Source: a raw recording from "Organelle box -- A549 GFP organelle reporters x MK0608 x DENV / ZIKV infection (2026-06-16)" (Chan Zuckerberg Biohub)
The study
Live A549 human lung adenocarcinoma cells carrying one GFP organelle marker and one mCherry virus reporter were filmed with or without dengue or Zika virus, and with the antiviral MK-0608 (an inhibitor of viral genome replication) or its solvent DMSO.

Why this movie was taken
It is one of 16 fields of the Zika plus MK-0608 (30 µM) condition with this marker; companion movies show Zika with DMSO and uninfected cells with either treatment. Fields of one well may overlap and are not independent replicates. Top left: GFP-SEC61B (endoplasmic reticulum), a maximum projection that may miss part of the cells' depth. Top right: label-free phase, one plane. Bottom left: mCherry pAL17, a ZIKV translocation sensor; from general knowledge, such sensors are anchored in the ER and enter the nucleus once cut by the viral protease. Bottom right: merge, GFP green, mCherry magenta. Spinning-disk confocal, 0.353 µm per pixel, gamma 0.7, fixed contrast; bright parts can saturate. Four frames, at 0, 6, 12 and 18 h after the first; filming began a few hours after virus addition, dose not given. Bleaching, drift and focus are uncorrected; cells may move, divide or detach unseen between frames.

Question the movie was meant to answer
In Zika-exposed cells given MK-0608, do the sensor's location and the ER's appearance change over 18 h, in which cells and when, and how does this compare with the other conditions?

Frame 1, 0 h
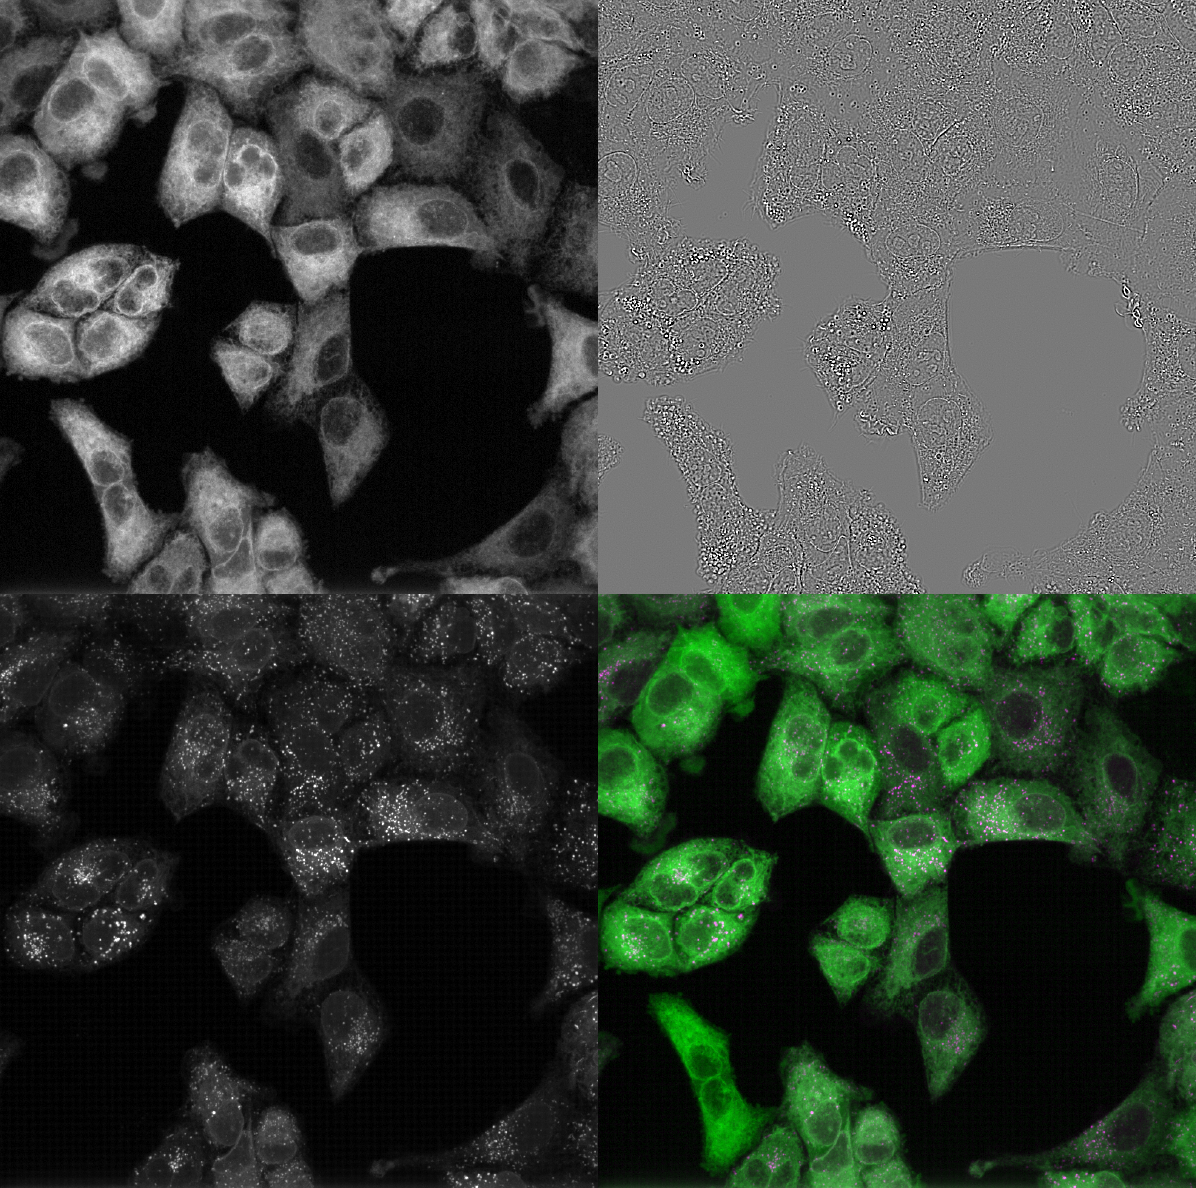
These A549 epithelial cells are set up to report two sides of a Zika infection: what happens to the ER, and whether the viral protease is active. SEC61B, a subunit of the ER translocon, marks the ER sheets, tubules and nuclear envelope. Zika translates its polyprotein on this membrane and remodels it into replication compartments. The viral protease NS2B-NS3 should cut the ER-anchored sensor and free mCherry to enter nuclei. MK-0608, a nucleoside analogue, blocks genome copying, so it should limit the protease made beyond that translated from incoming genomes.

At this point the cells show no clear sign of protease activity. The sensor lies in a faint cytoplasmic haze and around nuclear rims, and no nucleus clearly outshines its cytoplasm. Its many bright puncta, dense beside some nuclei, are probably mCherry accumulating in lysosomes, which it survives well, though sensor aggregates are possible; uninfected wells show the same puncta, so they do not report virus. The ER fills the spread cells and outlines their nuclei, without an obvious collapsed juxtanuclear mass. SEC61B level varies between cells, and several cells, two of them in a compact island, have lobed or multiple nuclei, as uninfected cells of this line also do. An elongated pair of ER-bright cells has almost no sensor, so they could not report cleavage. A silent sensor this early fits drug block, no infection, or too little time.

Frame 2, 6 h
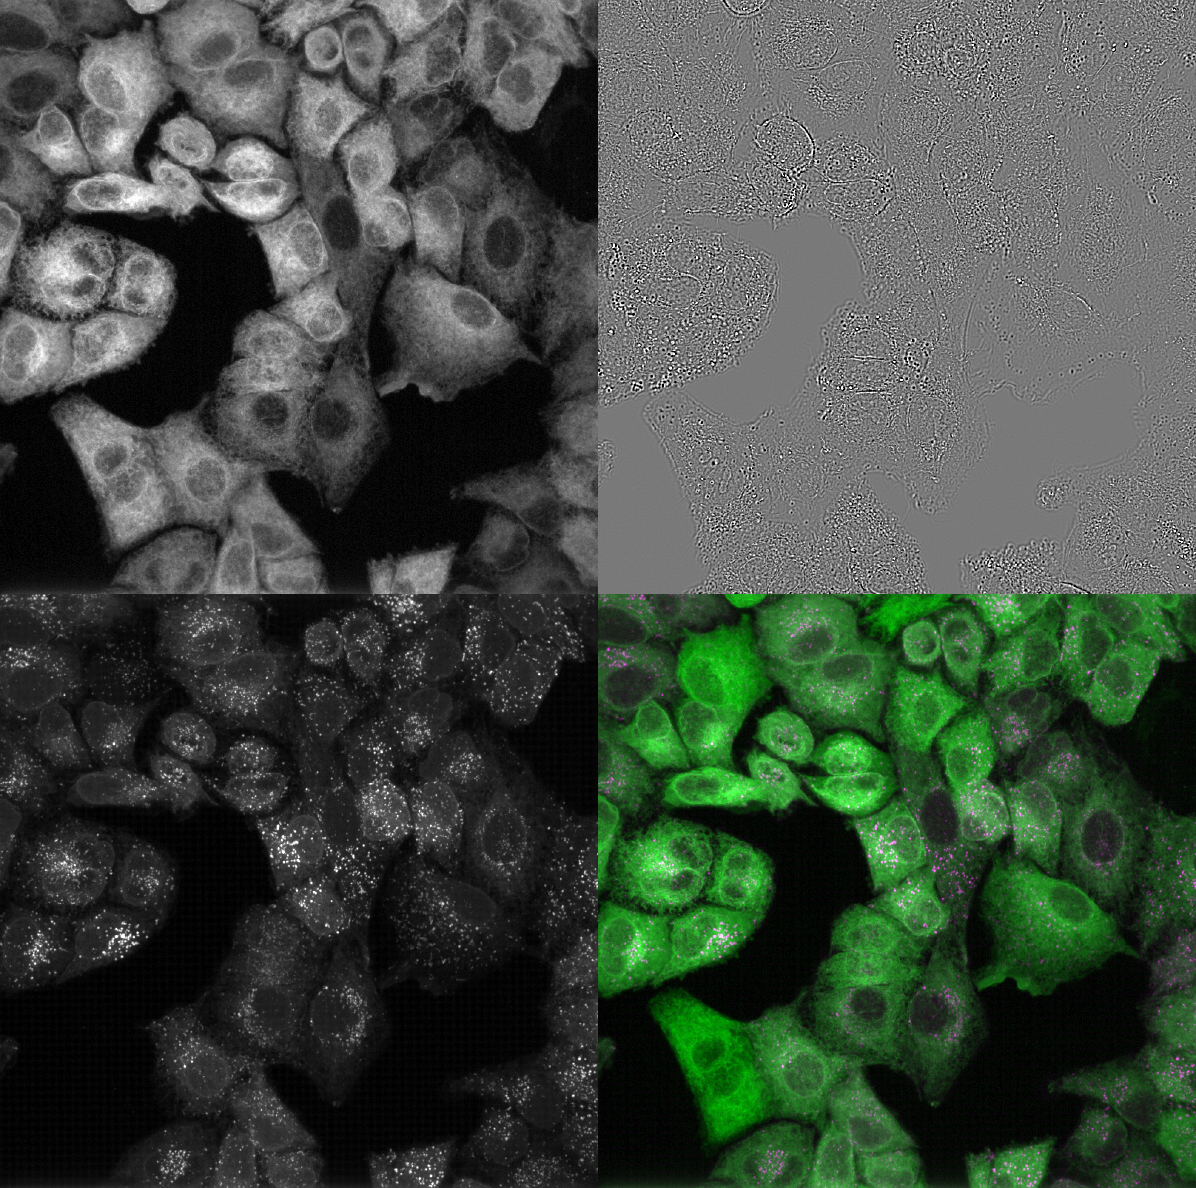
The cells spend these six hours moving, spreading and dividing, with no convincing sign that the viral protease has become active. They rearrange around the gaps and partly fill the large one, where a broad, fan-shaped cell now faces the open space with a ruffled edge, as migrating A549 cells do. Beside the other gap, two small rounded cells lie together, each with a dark central bar in both ER and sensor and no clear nuclear rim, so they are probably sisters finishing mitosis. The tightly apposed pair next to them, with nuclei already enclosed, is probably a slightly older set of daughters.

The sensor remains in puncta and faint cytoplasmic haze, and no nucleus clearly outshines its cytoplasm. In several cells the puncta gather more tightly beside the nucleus, as lysosomes often do, which is not cleavage. In the compact island, one large cell now concentrates SEC61B beside its lobed or paired nuclei while keeping a reticular fringe. Early viral remodelling is possible, but rounding or thickness could explain it, uninfected cells with lobed nuclei can look similar, and its sensor is not nuclear.

The sensor-poor "pair" shows no boundary between its nuclei, so it may be one binucleate cell. This field alone cannot tell drug block from absence of infection. In the two Zika plus DMSO fields compared, a few nuclei have already filled with sensor at this time.

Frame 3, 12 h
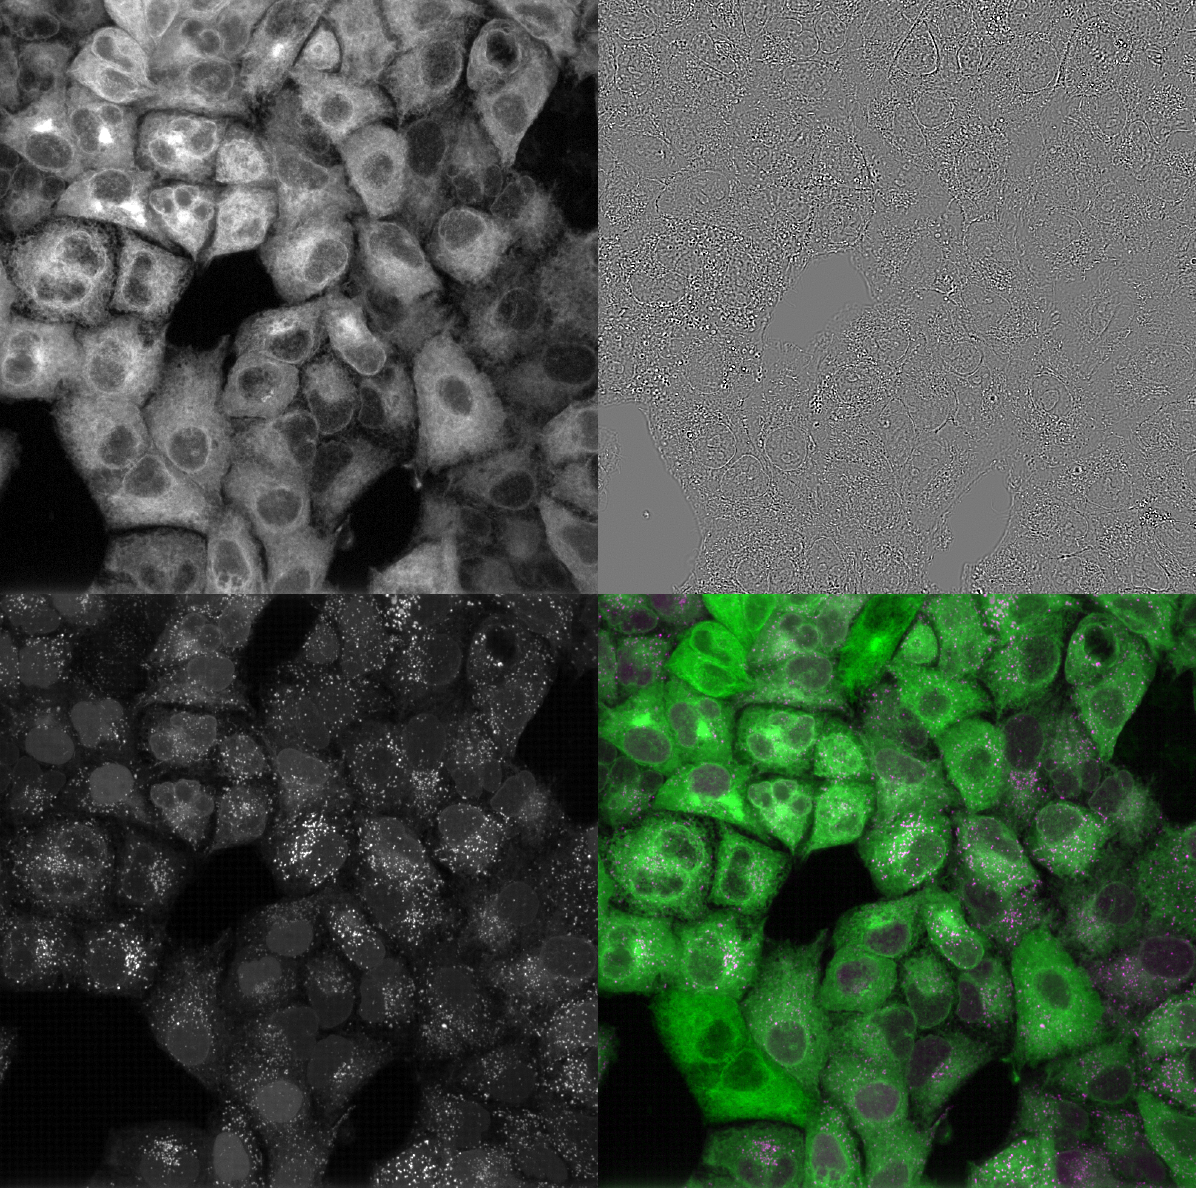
The viral protease has probably become active in a subset of cells despite MK-0608. Diffuse mCherry now fills some nuclei evenly and more strongly than the surrounding cytoplasm, as expected if NS2B-NS3 has cut the sensor from the ER. The signal is still modest. It is clearest in a cluster above the compact island and in scattered cells on the far side of the shrinking gap beside that island. Five cells of the cluster also hold dense SEC61B masses beside or between their nuclei, and at least one cell outside it does too. This fits ER gathered into viral replication compartments, although this reporter cannot identify those directly. In two of the five, the sensor fills the nucleus only weakly, so a dense ER mass need not wait for a strong sensor response.

Other cells keep reticular ER and no evident nuclear sensor. Among them is the large lobed-nucleus cell flagged at 6 h, which weakens the case that its ER was being remodelled early. Sensor-poor cells cannot report cleavage.

Uninfected fields at this time, with or without the drug, keep the sensor mostly outside nuclei and lack such ER masses, so both changes here probably depend on virus. In two Zika plus DMSO fields the response is already stronger: bright nuclear-type signal covers about 6-8% of the cell area, against about 1% here. MK-0608 therefore seems to have held the response back, though each condition is one well. The protease that did appear may come from incompletely suppressed replication or from translation of incoming genomes.

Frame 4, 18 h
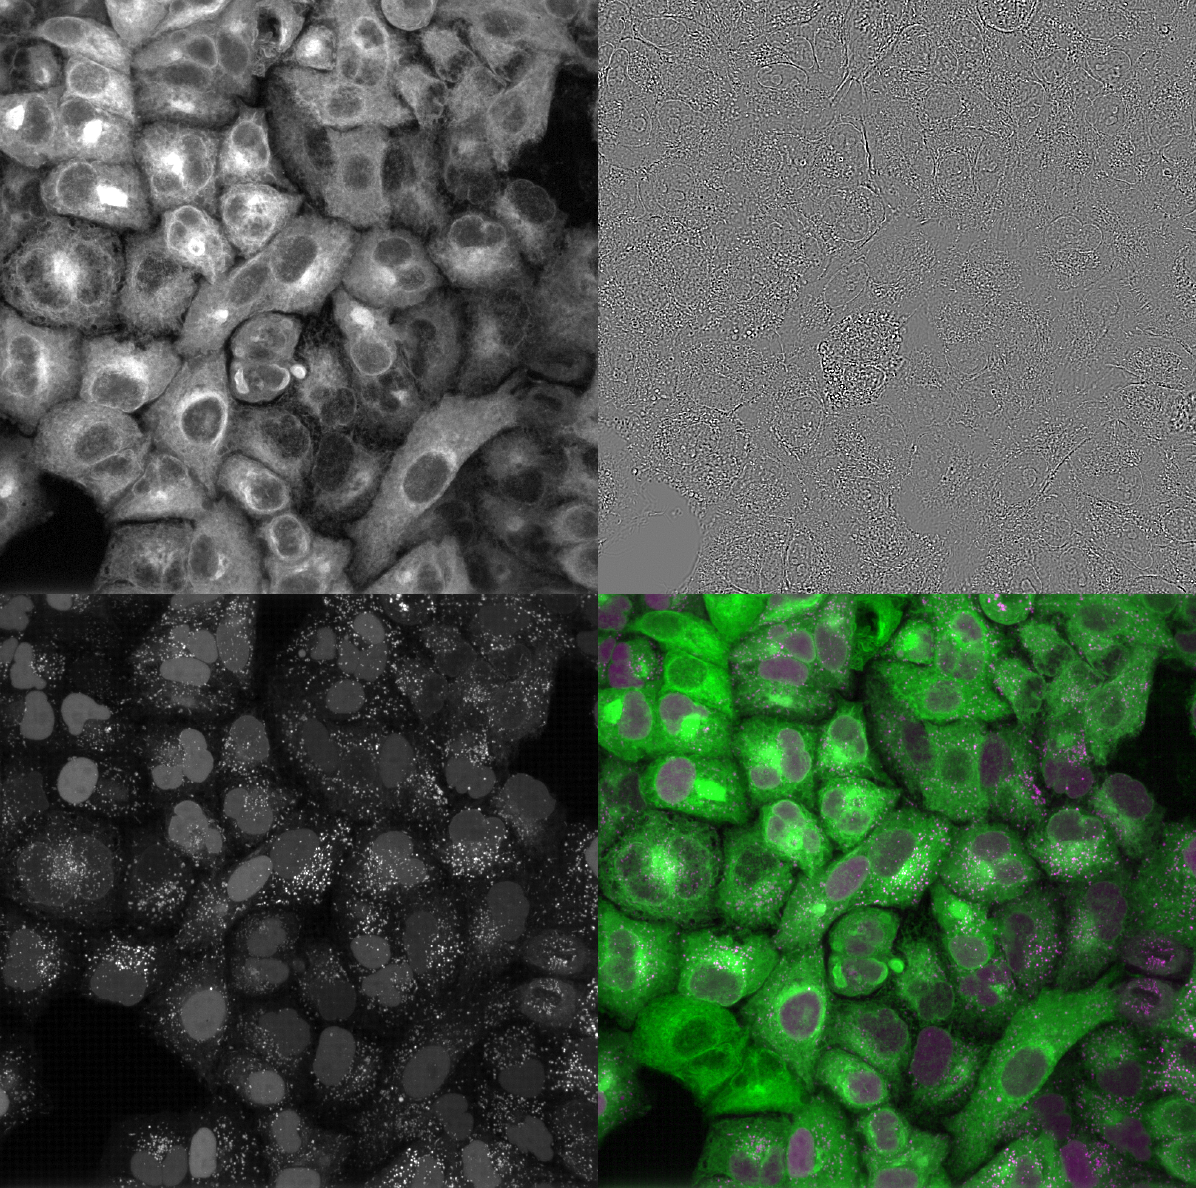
The sensor has now been cut in most cells that express it, so MK-0608 has not kept the viral protease silent. Diffuse mCherry fills many more nuclei, and those already positive at 12 h are mostly brighter, some nearly doubled. Later-starting infections or spread from neighbours could both add cells; these frames cannot separate them. Uninfected fields still show no such change, which makes Zika the likely cause.

The ER has reorganised further. Dense SEC61B masses beside the nucleus have gone from about six cells to roughly a dozen, and in the cluster above the compact island some nuclei bend around them. In A549 cells, Zika replication vesicles and modified ER are reported to gather on one side of the nucleus (PMC13288479). Other cells have nuclear sensor but still reticular ER. One sensor-poor cell now has its own small compact ER mass beside an indented nucleus, so infection may extend to cells the sensor cannot report. The large lobed-nucleus cell packs ER between its nuclear lobes without clear nuclear sensor, so it stays ambiguous.

Cells have closed both central gaps. Where the one beside the island was, a rounded, granular cell or pair, with nuclear sensor, condensed ER and a bleb, is probably dying. Elsewhere, two neighbours with parallel dark bars in ER and sensor are probably sisters in late mitosis, so division continues. In two Zika plus DMSO fields nuclei are brighter and their bright area is about 9-14% of cell area, against about 6% here, so the drug probably delayed and weakened the response.

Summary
A549 cells carry SEC61B to show the ER that Zika remodels, and an ER-anchored sensor whose mCherry should enter nuclei when the viral protease cuts it. At 0 and 6 h the cells moved, spread and probably divided, while the sensor stayed in cytoplasmic haze and puncta, probably partly lysosomal and also present without virus. By 12 h, diffuse mCherry modestly filled some nuclei, and five cells in the cluster above the compact island, plus at least one elsewhere, had dense juxtanuclear SEC61B masses. By 18 h, most sensor-expressing cells had nuclear mCherry, earlier positive nuclei were mostly brighter, and roughly a dozen cells had compact ER masses, some with nuclei curved around them. Other positive cells kept reticular ER, while two mass-bearing cells at 12 h had only weak nuclear sensor, so the order of the two changes probably varies or depends on sensor level. Viral protein synthesis probably drives both, but neither virus nor replication was seen directly. Cells closed both central gaps; at 18 h one rounded cell or pair was probably dying and another pair was in late mitosis. MK-0608 should limit genome copying, yet the sensor still responded, later and more weakly than with DMSO.

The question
Largely answered for these fields, with one well per condition. Both readouts changed despite MK-0608. The sensor was not convincingly nuclear at 0 or 6 h, was nuclear in a subset at 12 h, and in most sensor-expressing cells at 18 h. Dense ER masses appeared in about six cells at 12 h and roughly a dozen at 18 h. A second field of this well behaved similarly, though its ER masses were less evident at 12 h. In two Zika plus DMSO fields a few nuclei were already filled at 6 h, and bright nuclear-type signal covered about 6-8% of cell area at 12 h and 9-14% at 18 h, against about 1% and 6-8% in the two MK-0608 fields. The drug-treated cells thus looked at 18 h much as the DMSO cells did at 12 h, a lag of very roughly six hours. One uninfected field with each treatment showed neither broad nuclear filling nor dense ER masses at 12 or 18 h, so Zika is the likely cause. The drug is known to act at the onset of viral RNA synthesis and to be only moderately potent against Zika in other cells (PMC4862633), which fits partial suppression. Six-hour gaps leave onset times coarse, the large lobed-nucleus cell stayed ambiguous, and more wells are needed to size the drug effect.

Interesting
1. Nuclei curve around ER masses at 18 h. The masses may push on nuclei, or occupy existing hollows, since some nuclei were already lobed at 0 h and uninfected cells have lobed nuclei too. The association is clear in several cells, but its cause is uncertain. Frequent imaging with a DNA marker, then staining for dsRNA and lamin, would test the order and identify replication sites.

2. Positive cells cluster at 12 h, and at 6 h that area held probable new daughter cells. The cluster could reflect related cells sharing an infection or susceptibility, local spread, or uneven virus delivery. Confidence is low in one field. Tracking lineages and adding neutralising antibody after entry would help separate these, although direct cell-to-cell transfer might escape the antibody.

3. A sensor-poor cell gained a compact ER mass at 18 h. Infection may be remodelling ER in a cell whose sensor is too weak to report it, so sensor counts alone would miss some infected cells. Confidence is low, from one small mass. Staining the same field for a viral protein, and comparing sensor-poor cells in uninfected wells, would test this.

